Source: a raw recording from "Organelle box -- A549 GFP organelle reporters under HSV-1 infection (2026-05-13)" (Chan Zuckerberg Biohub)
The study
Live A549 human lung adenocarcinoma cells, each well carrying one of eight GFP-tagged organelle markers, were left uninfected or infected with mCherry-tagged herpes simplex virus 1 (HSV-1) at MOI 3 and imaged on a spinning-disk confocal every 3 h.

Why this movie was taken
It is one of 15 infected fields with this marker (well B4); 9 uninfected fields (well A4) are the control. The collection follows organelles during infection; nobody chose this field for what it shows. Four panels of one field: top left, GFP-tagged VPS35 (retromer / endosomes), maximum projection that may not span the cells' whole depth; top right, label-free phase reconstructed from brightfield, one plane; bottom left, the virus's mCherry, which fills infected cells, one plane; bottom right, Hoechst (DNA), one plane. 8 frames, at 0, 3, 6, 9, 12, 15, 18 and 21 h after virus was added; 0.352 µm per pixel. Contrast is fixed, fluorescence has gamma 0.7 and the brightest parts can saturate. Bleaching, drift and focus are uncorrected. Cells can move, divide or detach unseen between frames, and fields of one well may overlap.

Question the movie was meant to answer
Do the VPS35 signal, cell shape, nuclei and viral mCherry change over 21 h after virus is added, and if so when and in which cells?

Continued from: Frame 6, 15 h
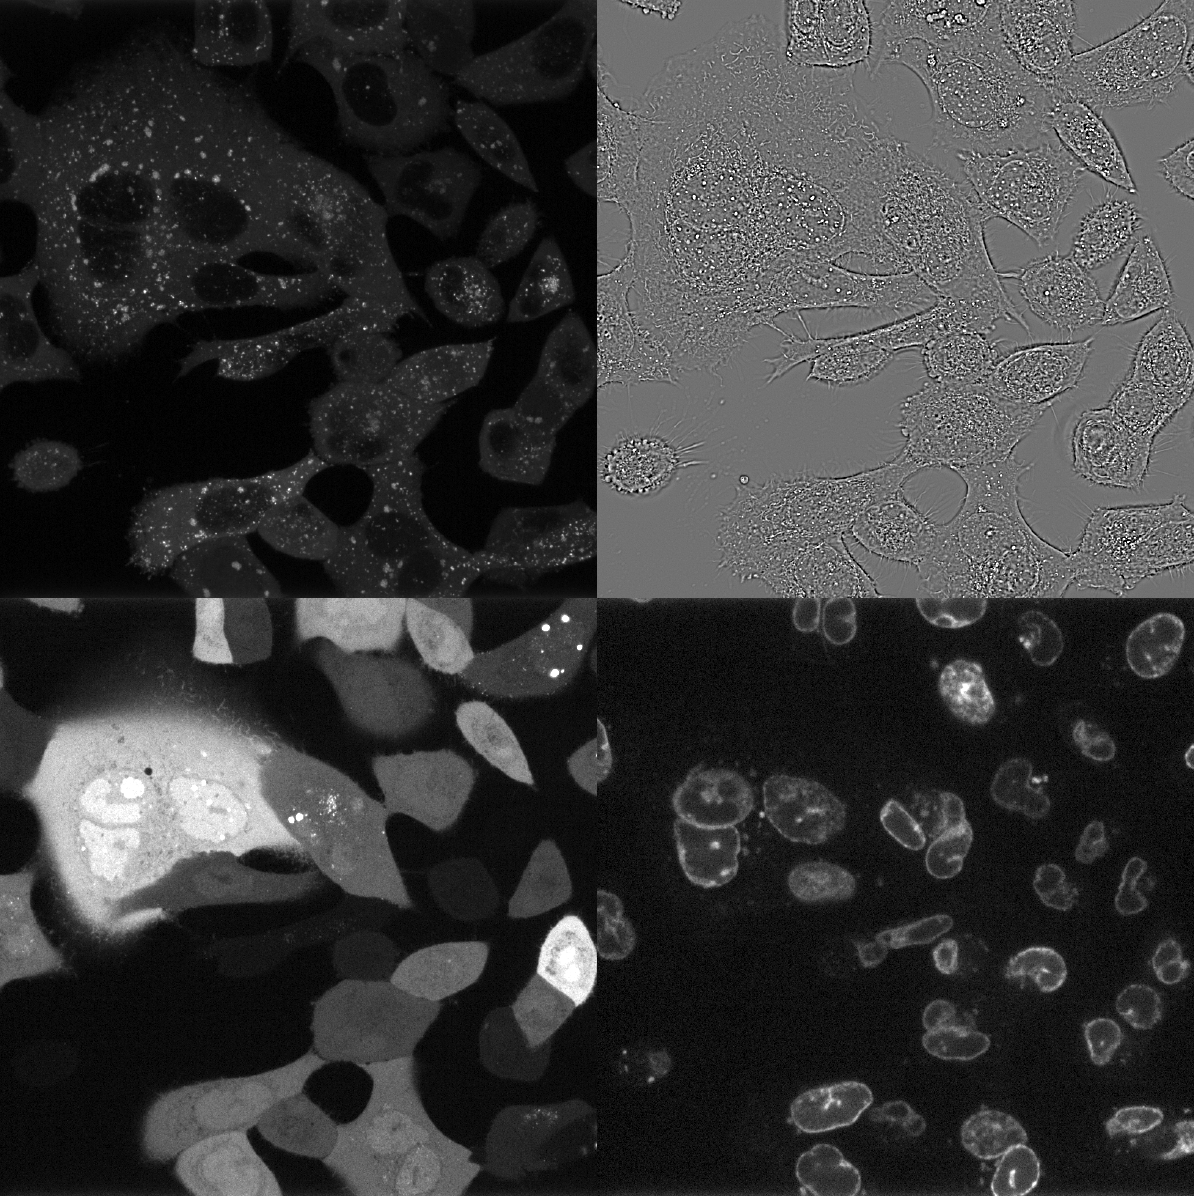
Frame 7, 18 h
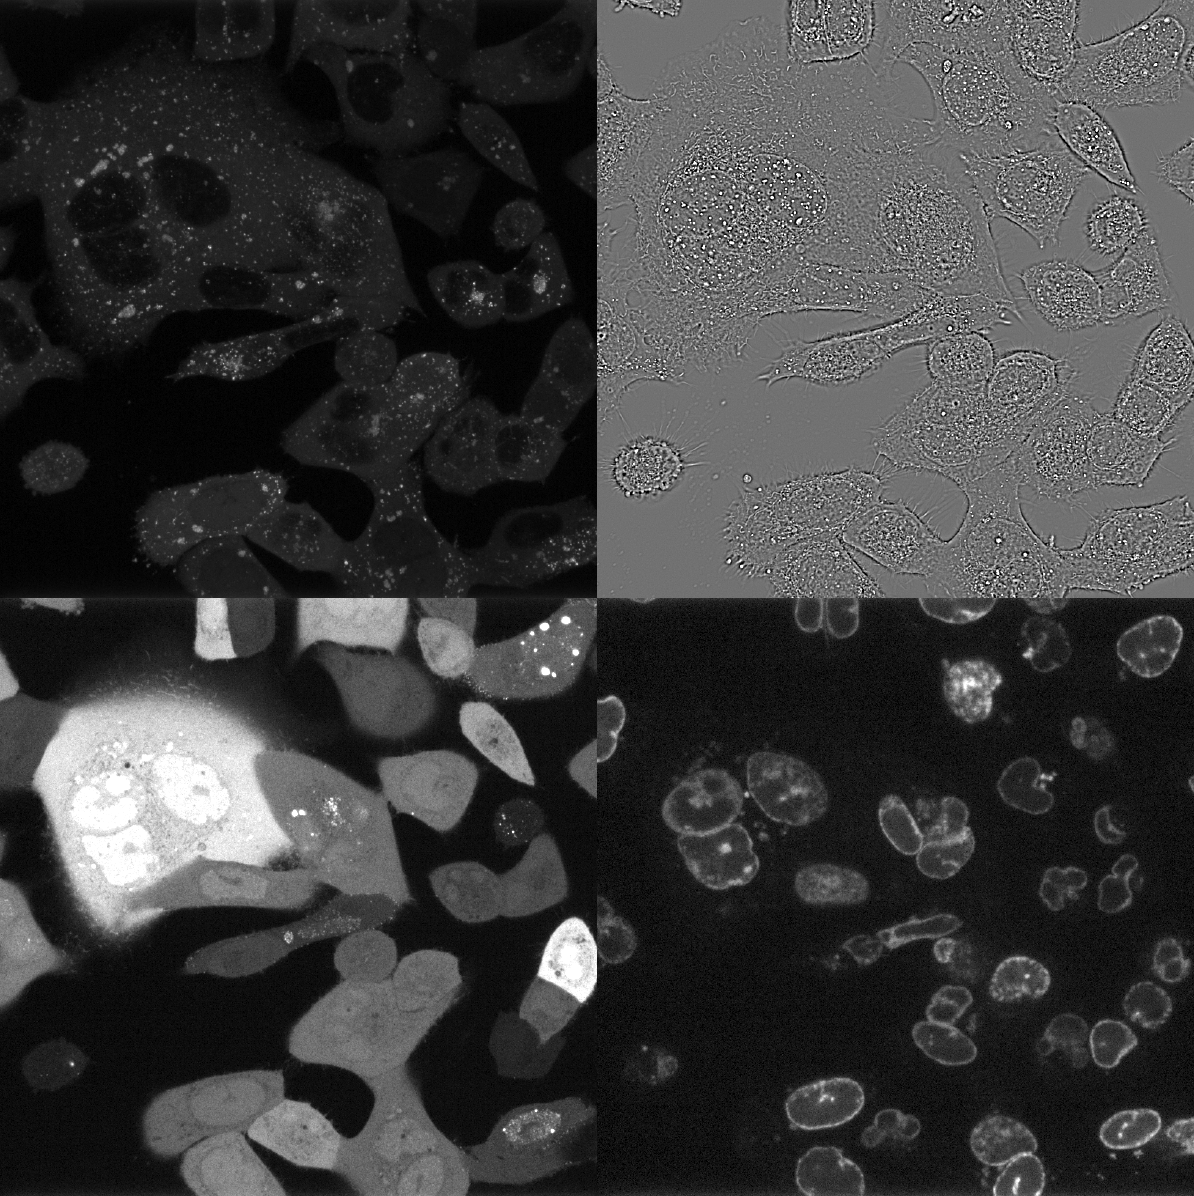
Late infection is still building by rising expression in separate cells rather than by new fusion. The lower-central cell more than doubles its mCherry and overtakes its right-hand neighbour, whose level holds steady. A thin edge in mCherry and phase still outlines that neighbour, and its VPS35 signal stays brighter, so their cytoplasms have not mixed. In the pair farther right, the dimmer left cell catches up with and slightly passes its partner. The small cell that respread near the bottom brightens past all its neighbours.

In the syncytium, mCherry nearly saturates and fills the third nucleus except for small gaps, though its DNA remains granular. mCherry bodies above the left nuclei overlie enlarged VPS35 patches, perhaps where viral proteins gather on or beside endosomal membranes; projection overlap cannot prove it. The right-hand border remains sharp.

Late starters continue: the thin elongated cell just beneath the spindle-shaped one, a small rounded cell at the right and the isolated lower-left cell are now clearly positive with specks. The bottom-right nucleus fills with specks, resembling the third nucleus's earlier stage. VPS35 remains punctate in every region, so retromer is still partly on endosomes, although the punctate share is below its starting level.

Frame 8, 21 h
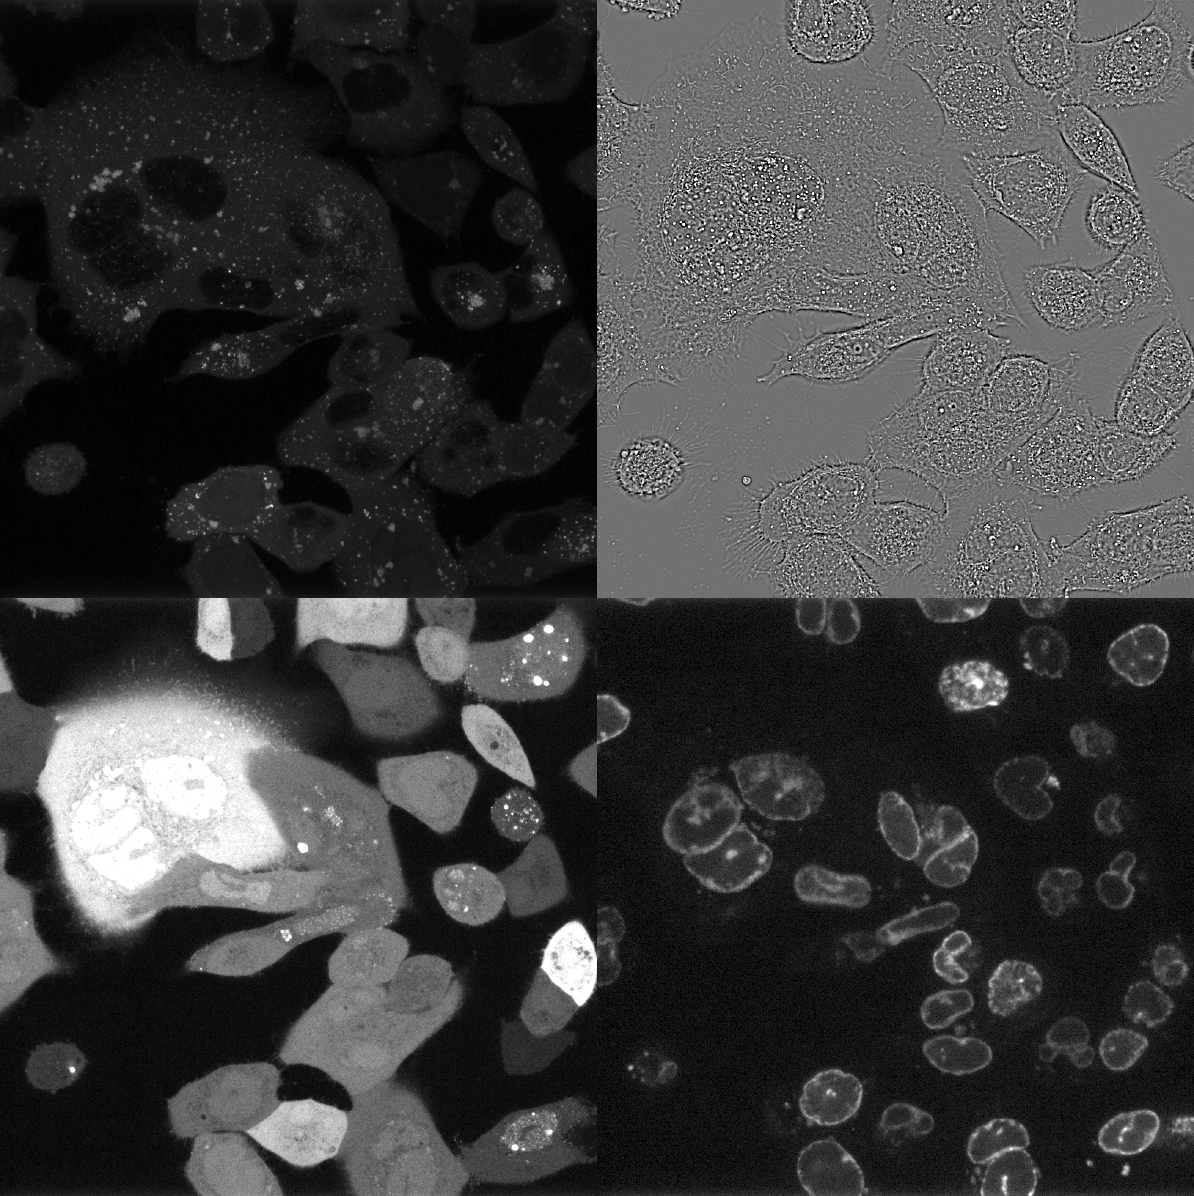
Infection is deepening in late-starting cells, with no clear new fusion. The spindle-shaped cell under the syncytium now repeats the earlier nuclear sequence: its DNA has cleared from an evenly filled interior to a rim and fold, while mCherry fills most of the nucleus. The small rounded cell at the right gains more and brighter mCherry bodies, and the isolated lower-left cell also brightens. Next to the syncytium, the two large bodies have given way to one dominant body, consistent with merging; that border remains sharp.

The lower-central cell is now clearly brighter than its rounded right-hand neighbour, across a distinct edge. In the right-hand pair the left cell rounds, fills with mCherry bodies and more than doubles its mCherry while its partner stays level; its VPS35 puncta gather again into a compact cluster.

In the lower left, one cell retracts, leaving long fibres and a rounder nucleus. VPS35 remains punctate and its syncytial patches persist, so some retromer stays membrane-associated this late. But VPS35 signal per cell area has fallen to about 40% of its 0 h level, against 75–80% in uninfected fields, and puncta hold only about 11% of it, down from 18%. Infected cells therefore probably lose VPS35 signal and some of its endosomal pool; host shutoff, known from other work (PMC7925104), could contribute.

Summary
Retromer, marked by VPS35, sorts cargo on endosomes while HSV-1 takes over the nucleus. At 0–3 h A549 cells form a connected sheet, with VPS35 puncta often clustered beside the nucleus and no viral mCherry. By 6 h a few cells express mCherry, some nuclei are losing interior DNA, and the sheet has retracted. By 9 h cells have fused in at least three places, probably through viral glycoproteins: a large three-nucleus syncytium, a second three-nucleus body on its right, and a pair at the bottom edge. Two lower-central cells probably join by 12 h. In the large syncytium, nuclear mCherry patches grow and merge while, in two of three nuclei, DNA is left at the rim and in clumps, fitting replication compartments that displace host chromatin. Other cells start between 9 and 18 h, and the spindle-shaped cell below the syncytium repeats the nuclear sequence by 21 h. mCherry also gathers into specks and larger bodies in several cells. VPS35 puncta persist throughout but hold less of the signal from 9 h; in the syncytium they coarsen from 12 h and form patches by its nuclei from 15 h.

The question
The movie answers this largely. mCherry changes most clearly: absent at 0–3 h, present in a few cells at 6 h, and in nearly all visible cells by 21 h. Nuclei change from 6 h, most clearly in the syncytium (12–21 h). Cell shape changes by 6 h, including in mCherry-negative cells; three uninfected fields keep spreading instead, so infection is the probable cause. Fusion is clear at 9 h. VPS35 signal per cell area falls to about 40% by 21 h, against 75–80% in uninfected fields, and the share in puncta falls from 18% to 11% while uninfected cells keep theirs; two other infected fields behave alike. Bleaching alone therefore does not explain the dimming, though cell rounding and focus may contribute, and protein loss is not measured directly. The early Hoechst drop occurs in uninfected cells too.

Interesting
1. The large syncytium stays sharply separated from its right-hand neighbour from 9 to 21 h, although both express mCherry and that neighbour is itself a three-nucleus syncytium formed between 6 and 9 h. Timing of glycoprotein display or receptor loss could limit fusion. The border is clear, the cause a guess. Membrane labelling, surface gD and nectin-1 staining, and faster imaging would test it.

2. mCherry bodies overlie enlarged VPS35 patches in the syncytium at 18–21 h. Viral proteins might gather on endosomal membranes, or simply aggregate nearby. Confidence is low because VPS35 is projected and mCherry is one plane. Matched z-stacks, correlative electron microscopy and VPS35 depletion would help.

3. One nucleus near the top stays bright and granular through 21 h, while its cell is mCherry-positive from 9 h and keeps brightening. Viral expression may proceed there without chromatin displacement, perhaps because replication is delayed. I am moderately sure of the pattern. ICP8 staining and viral DNA labelling would show whether compartments form.

